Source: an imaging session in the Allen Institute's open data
# A repeated film shifts activity from one set of inhibitory cells to another in mouse visual cortex

Averaged together, the inhibitory neurons in this patch of visual cortex hardly noticed that the mouse was watching the same clip over and over. Allowing for running and slow drift, their mean signal late in the repeats was within about 2% of its level during clips shown only once. That average hides an exchange. One set of cells, crowded just under the cortical surface, lost a fifth of its signal as the clip repeated. A smaller set, scattered through the depths, gained a fifth. The exchange took a quarter of an hour to build and, at the single switch to a different clip, was undone in about ten seconds.

The two sets were already distinguishable before any repetition, and relative to the activity that all cells shared, one tended to rise when the other fell. They look like the two ends of a standing circuit whose balance is tipped by recent visual experience, without any task or reward.

## The circuit and the experiment

Inhibitory neurons are a minority in the cortex, but they govern when excitatory cells fire and which inputs count. Other work has sorted them into families. Parvalbumin cells inhibit the bodies of excitatory cells. Somatostatin cells inhibit their dendrites, and many send axons up to layer 1, where feedback from other brain areas arrives. VIP cells mainly inhibit somatostatin cells, which inhibit them in return. Layer 1 also has its own inhibitory cells, many marked by the gene NDNF.

In this four-month-old female mouse, the calcium indicator jGCaMP8s was targeted to all inhibitory families alike, so no cell's family is known. Two-photon imaging followed 568 cells in a column of primary visual cortex 400 µm wide, at eight depths from 44 to 320 µm. That spans roughly layer 1 to the bottom of layer 2/3. Changes are given as percentages of a cell's fluorescence, which follows firing but is not a firing rate. Values are for the median cell unless stated otherwise.

The session was one of passive viewing within a learning study. The mouse watched 28 film clips once each, then one 81-second clip 20 times in a row, then 27 more clips once each. Each part lasted about 25 minutes. "New" here means not shown earlier in the session; what the mouse had seen on other days is unknown. The mouse was head-fixed on a disc and ran eagerly, for 71% of the 76 minutes and typically at 50 cm/s. The logged film times ran two seconds ahead of the cells' responses, matching an apparent unlogged lead-in, and were shifted to match.

## Repetition turns some cells down and others up

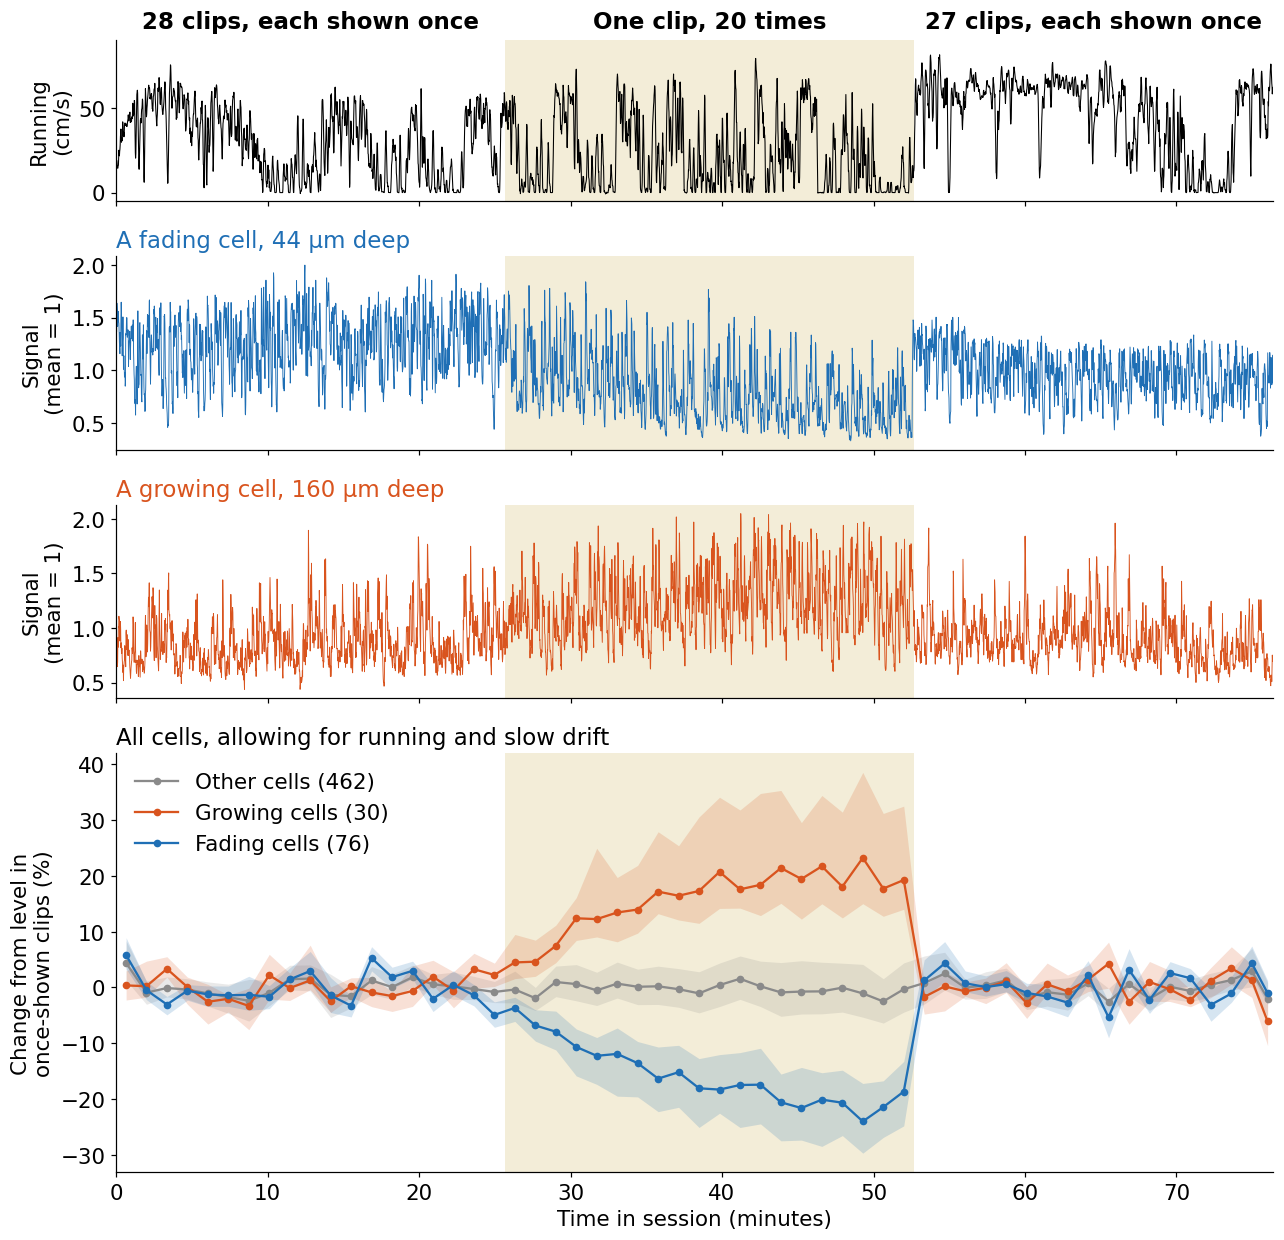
*Running, two strong example cells, and the three groups of cells (medians, with the middle half of cells shaded). The tan band marks the repeated clip. In the bottom panel, once-shown clips define zero.*

Seventy-six cells (13%) faded with repetition and 30 (5%) grew. To count, a cell had to differ by at least 10% in viewings 11–20 from its level in once-shown clips, allowing for running and slow drift, and it had to jump back when the repetition ended. With the cells' fluctuations shifted in time, usually none qualified, and never more than a handful.

On the first viewing, fading cells were only 4% below their usual level and growing cells about 4% above, so the clip's content explains little. By viewings 4–6 the groups were about 12% below and above. Over viewings 11–20 they were 20% below and 20% above. The most extreme cells lost 50% and gained 68%. The decline had a time constant of roughly seven viewings and the growth about five, or some nine and seven minutes. The remaining 462 cells changed by less than 1% at the median. The groups are the tails of a continuous spread, so their sizes depend on the cut-off, and other allowances for drift nearly double the number of growing cells.

Slow drift is a serious rival, because 30% of cells doubled or halved in brightness over the session, probably as the focus crept. Many raw rises and falls during the repeats were probably just that. But drift should not reverse at a change of film. Across that change, fading cells jumped up by about a quarter and growing cells dropped by 20%. Among cells picked for departing from their own slow trend, without reference to that moment, 99% of those that had fallen jumped back up. Of those that had risen, 91% dropped, though typically by only 9%. Fading was also similar in cells that were slowly dimming (20%) and slowly brightening (18%).

Opposed changes of this kind are known over days. When mice see the same grating daily, somatostatin cells in layer 4 become more active and parvalbumin cells less so, and a new grating reverses both (Hayden and colleagues, 2021, Journal of Neuroscience). This session shows a similar division emerging in the upper layers within minutes, although most of its fading cells lie too shallow to be parvalbumin cells. One possible cause is a gradual change in the synapses that this particular clip engages.

## The fading cells lie near the surface and were distinct from the start

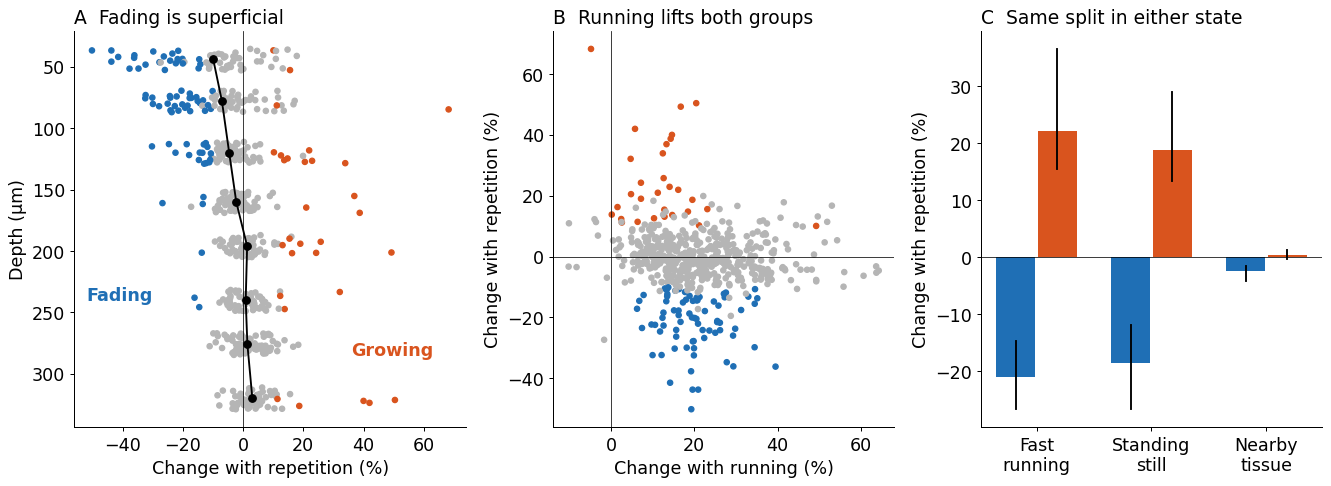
*Each dot is a cell; the black line joins the medians at each depth. Bars show group medians and lines the middle half of cells.*

Fading cells made up 36% of the cells at 44 µm, 39% at 78 µm and 20% at 120 µm. From 196 µm down, only 3 of 269 cells faded. The shallowest also faded most, by 26% at 44 µm against 13% at 120 µm. Growing cells had no clear preferred depth: 26 of the 30 lay at 120 µm or deeper, but so did three-quarters of all cells. The superficial fading shows without sorting cells at all. When the repetition ended, cells at the top two depths rose by 9% relative to those at the bottom four.

The two groups had different habits before the repeated clip ever appeared. During the opening clips, fading cells rose and fell together, with an average pairwise correlation of 0.48 against 0.28 among the other cells. They sat on a high plateau interrupted by dips, spending 61% of the time in the upper half of their range, against 48% for cells in neither group. Growing cells were mostly low, with brief bursts, and spent only 22% of the time in the upper half.

These early habits foretold what repetition would do. A cell's pattern of co-activity with the others in the first 26 minutes predicted its later change with a correlation of 0.83 in held-out cells, and 0.79 with depth accounted for. When cells were divided into eight clusters on that early activity alone, one cluster typically went on to fade by about 14%. A clearly growing cluster emerged less consistently.

Repetition therefore acts on differences that already exist, perhaps between cell types with shared inputs. Their identity is a guess. The fading cells' depth suits NDNF cells or shallow VIP cells. NDNF cells in auditory cortex respond less after repeated sounds that predict nothing (Abs and colleagues, 2018, Neuron). VIP cells in visual cortex are driven by novel images and suppressed by familiar ones (Garrett and colleagues, 2020, eLife). Chandelier cells, which also lose visual responses with experience, are a further candidate (Seignette and colleagues, 2024, eLife). The growing cells best resemble a subset of somatostatin cells.

## Running does not explain the exchange

The mouse ran for 75% of the opening clips, 54% of the repeats and only 20% of the last two viewings. It need not have tired of the clip, since it had already slowed to the same average speed in the quarter of an hour before the repeats. But about three seconds into the next new clip it set off again, and it ran for 96% of the following ten minutes. Any cell that follows running could thus pass for a novelty detector.

These cells did more than follow running. Running raised both groups, fading cells by 20% and growing cells by 13%, so less running cannot push them in opposite directions. Across all cells, the effect of running said almost nothing about the effect of repetition (correlation −0.11). In moments of fast running alone, above 40 cm/s, fading cells were still down 21% and growing cells up 22%. In moments of complete stillness both changes were about 19%.

Nor did the change leak in from the neuropil, the mesh of labelled fibres around each cell. That tissue changed by only about 2% or less around either group. With its glow left in the cells' signals, the changes were diluted to −14% and +10%.

No pupil or eye measurements were available, so a form of arousal or attention that leaves running untouched remains possible. It would have to be selective, because allowing for the activity of the other inhibitory cells, most of which track the animal's state closely, left the exchange intact. The simplest reading is that movement and repetition reach this circuit by different routes, one broad and one narrow.

## The change varies by scene and lifts soon after a new clip begins

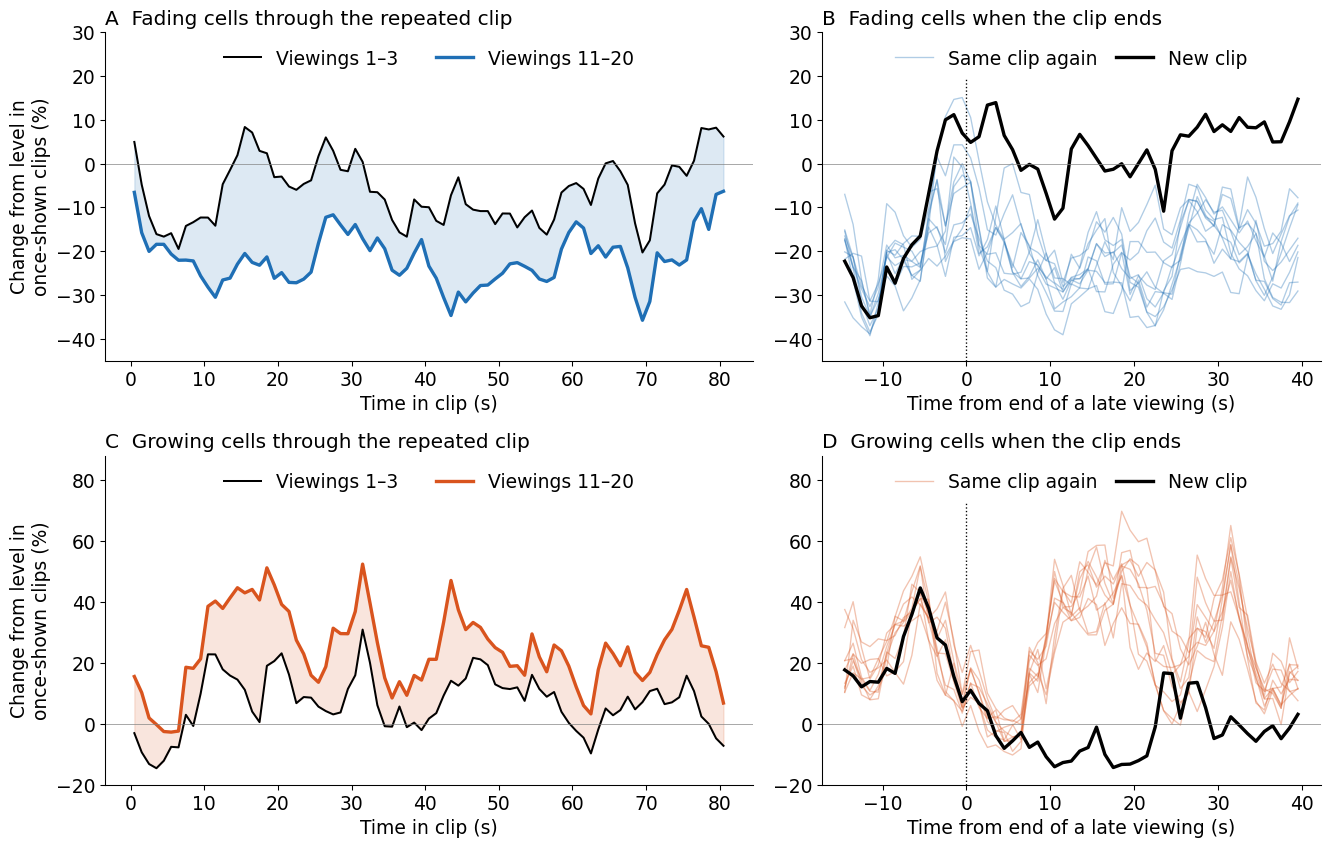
*Left: group averages through the clip, early and late. Right: the ten late restarts of the same clip, compared with the single switch to a new one. The fading cells had begun to rise before the switch.*

What took many minutes to build was quickly gone. Between 10 and 20 seconds into the new clip, the fading group was close to its usual level. At the same point in the ten preceding restarts it had averaged nearly a quarter below. The growing group was 11% below its usual level, where the repeated clip had put it 35–49% above. Cells in neither group were at much the same level in both cases. Over the whole first 81 seconds of new film, both groups were within about 2% of their usual levels.

The reset may have been faster, but the first seconds cannot show it. The fading group was 14% above its usual level at two to four seconds, yet it was already about 10% above just before the switch, and the other cells rose with it. The switch also happened only once, brought its own scenes and coincided with a burst of running.

The change was uneven across the clip. From early to late viewings, the fading group lost 24% between seconds 12 and 23, at first one of its best stretches, but only 5% between seconds 2 and 7, one of its weakest. In individual cells the contrast was mild. Fading cells lost about 12% at the moments that first drove them best and 10% at their weakest. Growing cells gained about 18% and 15%.

Losses at both peaks and troughs could come from weaker excitation or from added inhibition. Because the cells recovered so quickly with new footage, they were probably not simply fatigued, and the trace may lie in the inputs that the clip recruits. It could be as simple as adaptation to the clip's visual features earlier in the pathway, or a loss of attention to it; it need not be recognition of the sequence.

## The two groups fluctuate in opposition

Inhibitory cells here mostly fluctuated together, even after the film's average effect and running were accounted for. Among the cells in neither group, fewer than a tenth of pairs were negatively correlated. Among pairs of one fading and one growing cell, 77% were, though weakly, typically at about −0.07.

The two group averages correlated at −0.23, whereas random groups of the same sizes and depths correlated at +0.71 to +0.92. With the fluctuation common to all cells set aside, the correlation was −0.73. On a viewing when the growing cells answered a scene more strongly than usual, the fading cells tended to answer it more weakly. The opposition relative to the common fluctuation was already there in the opening clips (−0.61), and it barely changed between early and late repeats (−0.71 and −0.73). Repetition seems to shift the balance of an existing opposition without tightening it.

A known connection could do this. In auditory cortex, somatostatin cells strongly inhibit layer 1 NDNF cells and receive much weaker inhibition back (Abs and colleagues, 2018). If repetition strengthened the drive to somatostatin cells, superficial cells would fade as a consequence.

Three results limit that reading. The outright negative correlation appeared during running (−0.36) and hardly at all in stillness (−0.04), although fading occurred in both states. It also depended on removing the shared neuropil glow, without which it was +0.12 and just under half the pairs were negative; only the opposition relative to the common fluctuation was unaffected. And the scenes where one group grew most matched only loosely those where the other faded most (about −0.3 on independent viewings). A third input acting oppositely on the two groups remains as plausible as direct inhibition.

## Every cell follows the film, and preferences mostly hold

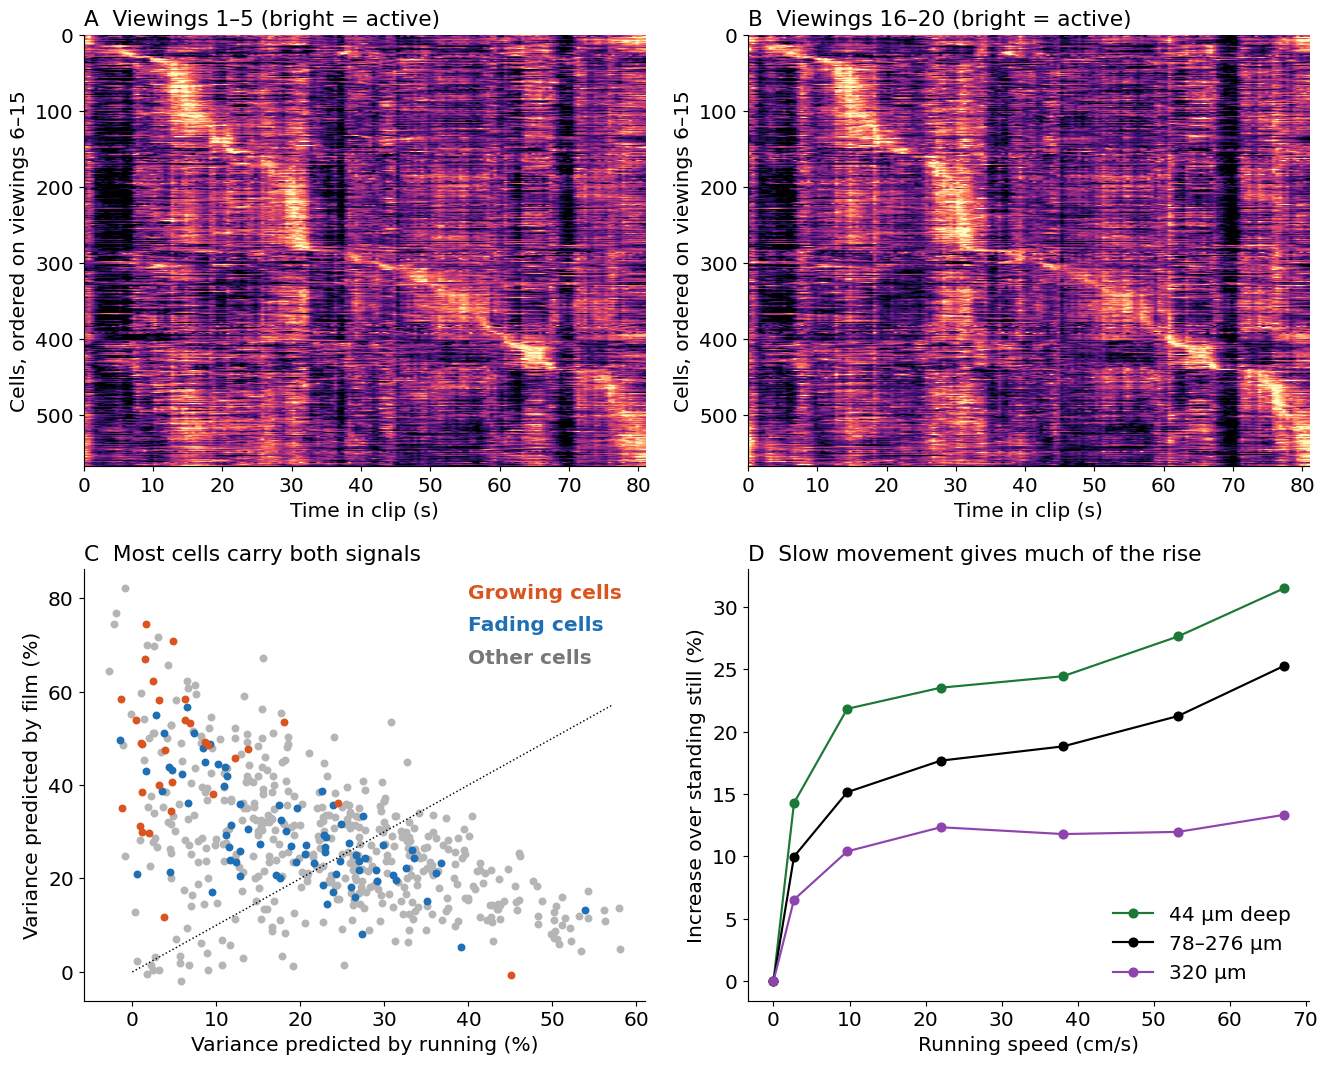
*Top: each row is one cell, scaled to its own range and in the same order in both panels. Bottom: how film and running share the cells, and how the signal rises with speed.*

No cell proved indifferent to the film. All 568 repeated their time course across viewings more than chance allows, and virtually all still did with running and neuropil accounted for. The 16 least reliable had about three times the usual measurement noise, so they may simply have been hard to see. Wholly silent cells could have escaped detection.

On held-out viewings, the film predicted 27% of a typical cell's variance, running 22%, and the two together 56%. Growing cells were unusually visual, with 48% predicted by the film and 4% by running. Cells shared much of their response, as the vertical bands in the figure show: one common time course held 31% of the repeatable activity, and ten held 82%. Yet the cells differed enough that a single second of their activity identified which of the clip's 81 seconds was on screen 95% of the time, against about 1% by chance.

Each cell largely kept its preferred moments. Its early and late response profiles correlated at 0.65, close to the 0.75 and 0.69 found between sets of viewings within the early and late periods. Relative to that ceiling, similarity was 0.94 overall, 0.97 in fading cells and 0.88 in growing cells. Fading cells did change at the very outset, and measured from the first three viewings alone their similarity was 0.84. Patterns from the first five viewings still identified the second on screen 87% of the time in the last five, against 91% in viewings 6–10.

Broad, steady responses are what one would expect if each inhibitory cell pools many nearby excitatory cells through connections that change little in half an hour. Repetition mainly altered how active a cell was, with only modest changes in when it was active.

## Movement lifts almost the whole population

Running significantly raised 542 cells (95%) and lowered only five. The typical increase was 20%, and much of it came at low speeds. Creeping at 1–5 cm/s gave 10% (about 7% away from faster bouts), a walk of about 10 cm/s gave 15%, and running above 60 cm/s gave 24%. Across 71 starts from rest, the population reached half its rise about 0.2 seconds after the disc began to turn. For the same scenes, running enlarged the film-driven swings about 1.3-fold.

Depth mattered only at the extremes. Running added about 25% at 44 µm, 19–22% at each of the six middle depths, and 11% at 320 µm, where speeds beyond about 20 cm/s added almost nothing. Brain movement is an unlikely cause of the rise, because a shift of focus should brighten some cells and dim others. Cells that drifted brighter over the session and cells that drifted dimmer both gained about 21% with running.

This agrees with reports that running activates VIP, somatostatin and parvalbumin cells alike during visual stimulation (Pakan and colleagues, 2016, eLife). The steep rise at low speeds suggests a change of brain state, perhaps carried by acetylcholine, more than a measure of speed. The stronger effect at the shallowest depth fits the finding that inhibitory types with more axon in layer 1 are more active during arousal (Bugeon and colleagues, 2022, Nature).

## What this may mean

In this one mouse, the inhibitory population carried three largely separable signals. The film set the pattern across cells, movement raised nearly all of them, and repetition lowered a superficial group while raising a sparse, scattered one.

If the guessed identities are right, familiar and new scenes meet different mixtures of inhibition on the dendrites of excitatory cells: more from layer 1 cells for new scenes, and increasingly from somatostatin cells for familiar ones. That could change how feedback is admitted while the description of the scene stays nearly the same. Excitatory cells were not recorded, and the repeated clip never returned, so neither the effect on cortical output nor the lifetime of the trace is known. The clearest prediction is that molecular labelling of these same cells would place the fading and growing groups in different families.

